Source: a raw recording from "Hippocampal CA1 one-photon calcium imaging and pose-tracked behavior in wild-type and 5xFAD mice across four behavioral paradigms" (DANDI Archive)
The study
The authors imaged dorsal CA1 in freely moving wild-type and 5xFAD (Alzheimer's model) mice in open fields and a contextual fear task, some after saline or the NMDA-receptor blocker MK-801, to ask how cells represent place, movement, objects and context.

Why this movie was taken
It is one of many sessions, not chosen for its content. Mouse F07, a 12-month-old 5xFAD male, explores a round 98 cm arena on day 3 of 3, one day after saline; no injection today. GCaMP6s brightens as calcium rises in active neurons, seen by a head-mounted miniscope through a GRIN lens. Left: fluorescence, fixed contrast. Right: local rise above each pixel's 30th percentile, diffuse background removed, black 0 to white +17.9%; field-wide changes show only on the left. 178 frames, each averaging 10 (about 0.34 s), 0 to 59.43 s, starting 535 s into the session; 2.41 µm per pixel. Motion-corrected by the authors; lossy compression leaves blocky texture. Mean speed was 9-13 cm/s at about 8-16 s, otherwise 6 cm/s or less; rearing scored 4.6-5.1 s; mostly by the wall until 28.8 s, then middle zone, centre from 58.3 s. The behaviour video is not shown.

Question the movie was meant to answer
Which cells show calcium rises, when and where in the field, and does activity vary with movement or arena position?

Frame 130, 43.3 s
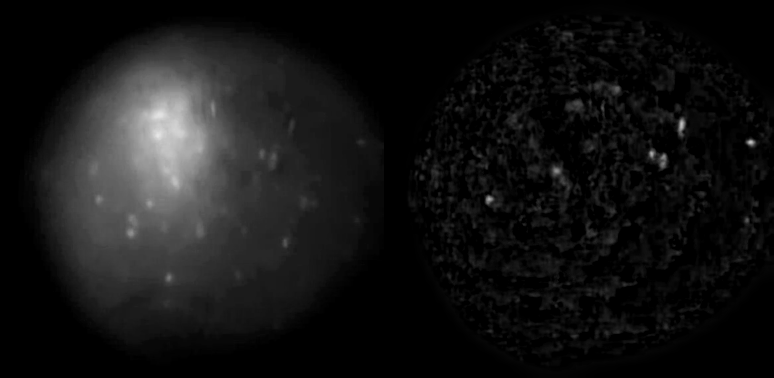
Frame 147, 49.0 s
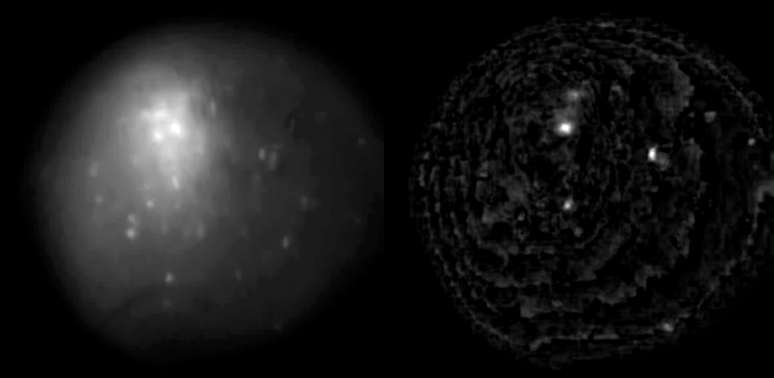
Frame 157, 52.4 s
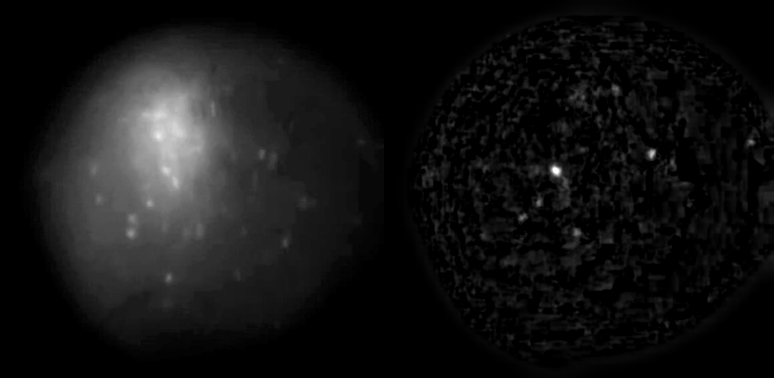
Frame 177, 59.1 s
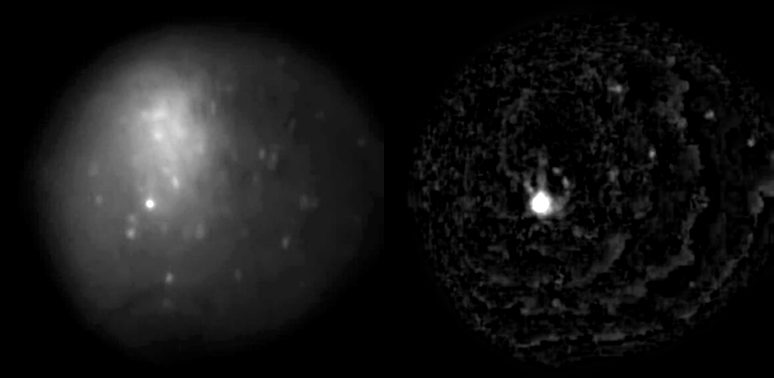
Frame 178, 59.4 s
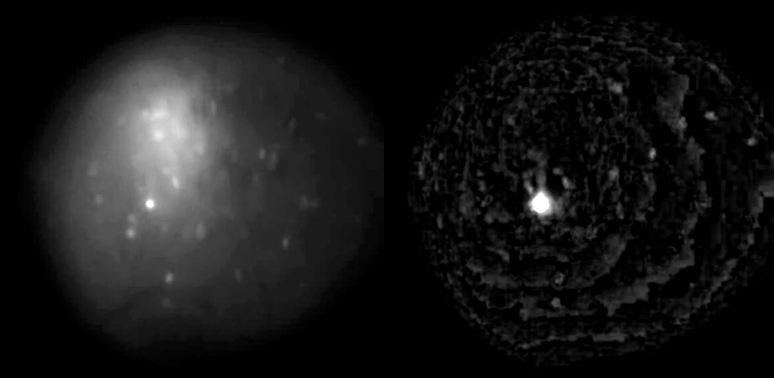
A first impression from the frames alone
One neuron climbs in two steps to a sustained, clipped calcium peak, far above its earlier response. Seen: the soma is barely raised at 52.4 s, strong and compact at 54.1-55.7 s, much larger and clipped at 57.4 s, and still clipped at 59.4 s, when it also stands out in raw fluorescence. The same soma was only weakly active at about 18-24 s near the wall (about a fifth as strong, from the notes). The rise begins before centre entry at 58.3 s and while the mouse is slow. Known from other work: dendritic plateau potentials can cause large, prolonged firing in CA1 and can abruptly create or strengthen a place field. Inference: two successive plateau-like episodes, a strong response to approaching the centre, or single-cell hyperexcitability could all produce this. A cell changing its gain within a session would be the most interesting reading, but one event cannot show it.

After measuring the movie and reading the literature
One CA1 neuron's calcium climbs in two steps
While the mouse was almost still, one hippocampal neuron brightened slightly, held for about two seconds, then jumped to roughly ten times its earlier response; the event is real but was seen once in one cell, its cause is untested, and the clip ends before it decays.

What cannot be tested comes first. Naming a cause needs voltage or spikes, the mouse's coordinates, later visits to the same place and the decay after 59.4 s. None is in this clip. The count is one event in one cell.

That event is real. A compact neuron below the bright glow in a 12-month-old 5xFAD mouse brightens from about 51.4 s, holds a shelf at 11-12 baseline SD from 54.4 to 56.1 s, then jumps at 56.4-56.7 s to 64 SD by the end. The centre is clipped from frame 172, but the unclipped rim shows the same staircase. The earlier response (about 16-30 s) is a ninth to a thirteenth as large, not a fifth; clipping hid the difference.

It behaves as one source: centroid within 0.6 px, footprints r 0.82. Drift is at most 0.25 px, no frames repeat, and none of 47 other peaks rises with it. Background brightness does rise slightly at the same time and is subtracted. Averaging, compression and excerpting could not create it; contrast clipped it and the excerpt removed its decay.

Crossing into the centre did not trigger it: the jump precedes centre entry by about 1.7 s, at 1 cm/s. The same cell was silent in the day-2 movie, centre time included.

How unusual is it? Large peaks at least five times the cell's next event are common, 45 of 119. The staircase is less common: 4 of 119 in the first strict test, up to 11 with looser thresholds, and only this one at the tightest. One wild-type mouse has a similar shape. These thresholds were set after seeing the event.

I commit, at about 70%, to two bouts of firing summed by a slow indicator. A simple model with assumed decays of 1-7 s fits the trace, with a second bout of 2-3 s; at 4 s decay the shelf needs almost no firing. A plateau may have taken part (about 30%). A streak rises in one direction from the soma, but whether it was proportionally present at step one is below noise.

The nearest paper I opened, PMC12483510, shows that large solitary CA1 events often form no place field, so size alone does not imply plasticity. CA1 cells can fire strongly in place at rest (PMC13400744), and another amyloid model had fewer hyperactive cells in quiet wakefulness (PMC9723144). What remains new is one example of a shelf before a jump in a freely moving, nearly still mouse. The record does not mention it, and no dataset paper was found.

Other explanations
1. Dendritic plateau / complex-spike burst. Test needed: voltage or a calibrated dendritic signal; not available. About 30% that a plateau took part (overlaps with the main explanation); under 5% that a place field was created or strengthened. For: strong jump, best-fit second bout 2-3 s, streak in one direction only. Against or missing: scaling predicts a step-one streak of about 1.3 units, inside noise (SD 0.8-1.6), so a dendritic switch is not shown; scatter along the nearby glow is not excluded; 2-3 s of drive is also ordinary in-field firing.
2. Place or zone tuning: about 40% that position contributes. Test needed: coordinates and repeat passes; not available. Against a zone-entry trigger: the jump precedes scored centre entry by about 1.7 s at 1 cm/s. Against a simple centre cell: silent during day-2 centre time (maximum 5.2 units). Against a purely movement-driven response: the mouse was nearly still.
3. 5xFAD hyperexcitability: about 8%. Test needed: genotype groups; only one wild-type movie. It contains one similar staircase, lost at the strictest threshold.
4. Two overlapping cells: about 5%. Tested and disfavoured: centroid within 0.6 px, footprints r 0.82. Cells stacked in depth are not excluded.
5. Motion, focus, display or averaging artefact: under 2%.
6. Dying or damaged cell: about 4%. Recovery from the earlier response argues against; recovery from this one is untested.

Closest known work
Nearest opened: PMC12483510 (passages), two-photon CA1 somatic calcium in head-fixed mice. Same: sudden large somatic events, some larger than those that form place fields. Differs: laps test the consequence; in about a quarter of sessions a larger "solitary" event formed no field. Left as new here: only one example with a shelf before the jump, in a freely moving, nearly still mouse; no new mechanism.
PMC13400744 (passages): CA1 place cells in head-fixed mice at rest. Same: strong single-cell firing in awake immobility; in-field gain rises with arousal in about half of place cells; single-cell stimulation at rest can induce fields. Differs: electrical recording with whisker/pupil state.
PMC9723144 (passages): APP/PS1 freely moving CA1 calcium plus LFP. Same: amyloid model, CA1 calcium. Differs: in quiet wakefulness event rates and hyperactive cells were reduced.
PMC13247236, PMC8776257, PMC10327443 (abstracts only, a check, not opened): plateau-type or behavioural-timescale plasticity in CA1.
PMC12405281 (abstract only, checks, not opened): one-photon CA1 imaging in 5xFAD during fear conditioning.

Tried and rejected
- Loose plateau detector (peaks above 8 units) flagged 16 of 37 cells in the main movie; too permissive, replaced by a stricter test on peaks above 25 units.
- That stricter test is threshold-dependent: 4, 6 or 11 of 119 under three settings, 1 of 119 at the tightest. My first statement that such staircases are not unusual was too strong and is narrowed.
- Some of the 119 peaks may be processes or blends rather than separate cells (a check picture); they are counted as peaks.
- Second-step centroid from clipped frames has a hollow centre; replaced by unclipped pixels and early frames.
- Streak as a test of a dendritic switch: too weak at step one. Processes are clear beside bright cells in F54 and faint in the F07 day-2 neighbour.
- Forward model: best fits only; shorter second bouts fit less well but their residuals were not printed.
- Population synchrony: no rise at the jump; events shorter than 0.34 s cannot be seen.
- Genotype comparison: one wild-type movie; not testable.
- Raw-data origin: resizing and lossy blocks cannot make a single-soma 64 SD rise; fixed contrast did clip it; the 30th-percentile baseline affects only the right panel, and the result holds in the left; the 60 s excerpt cuts off the decay.

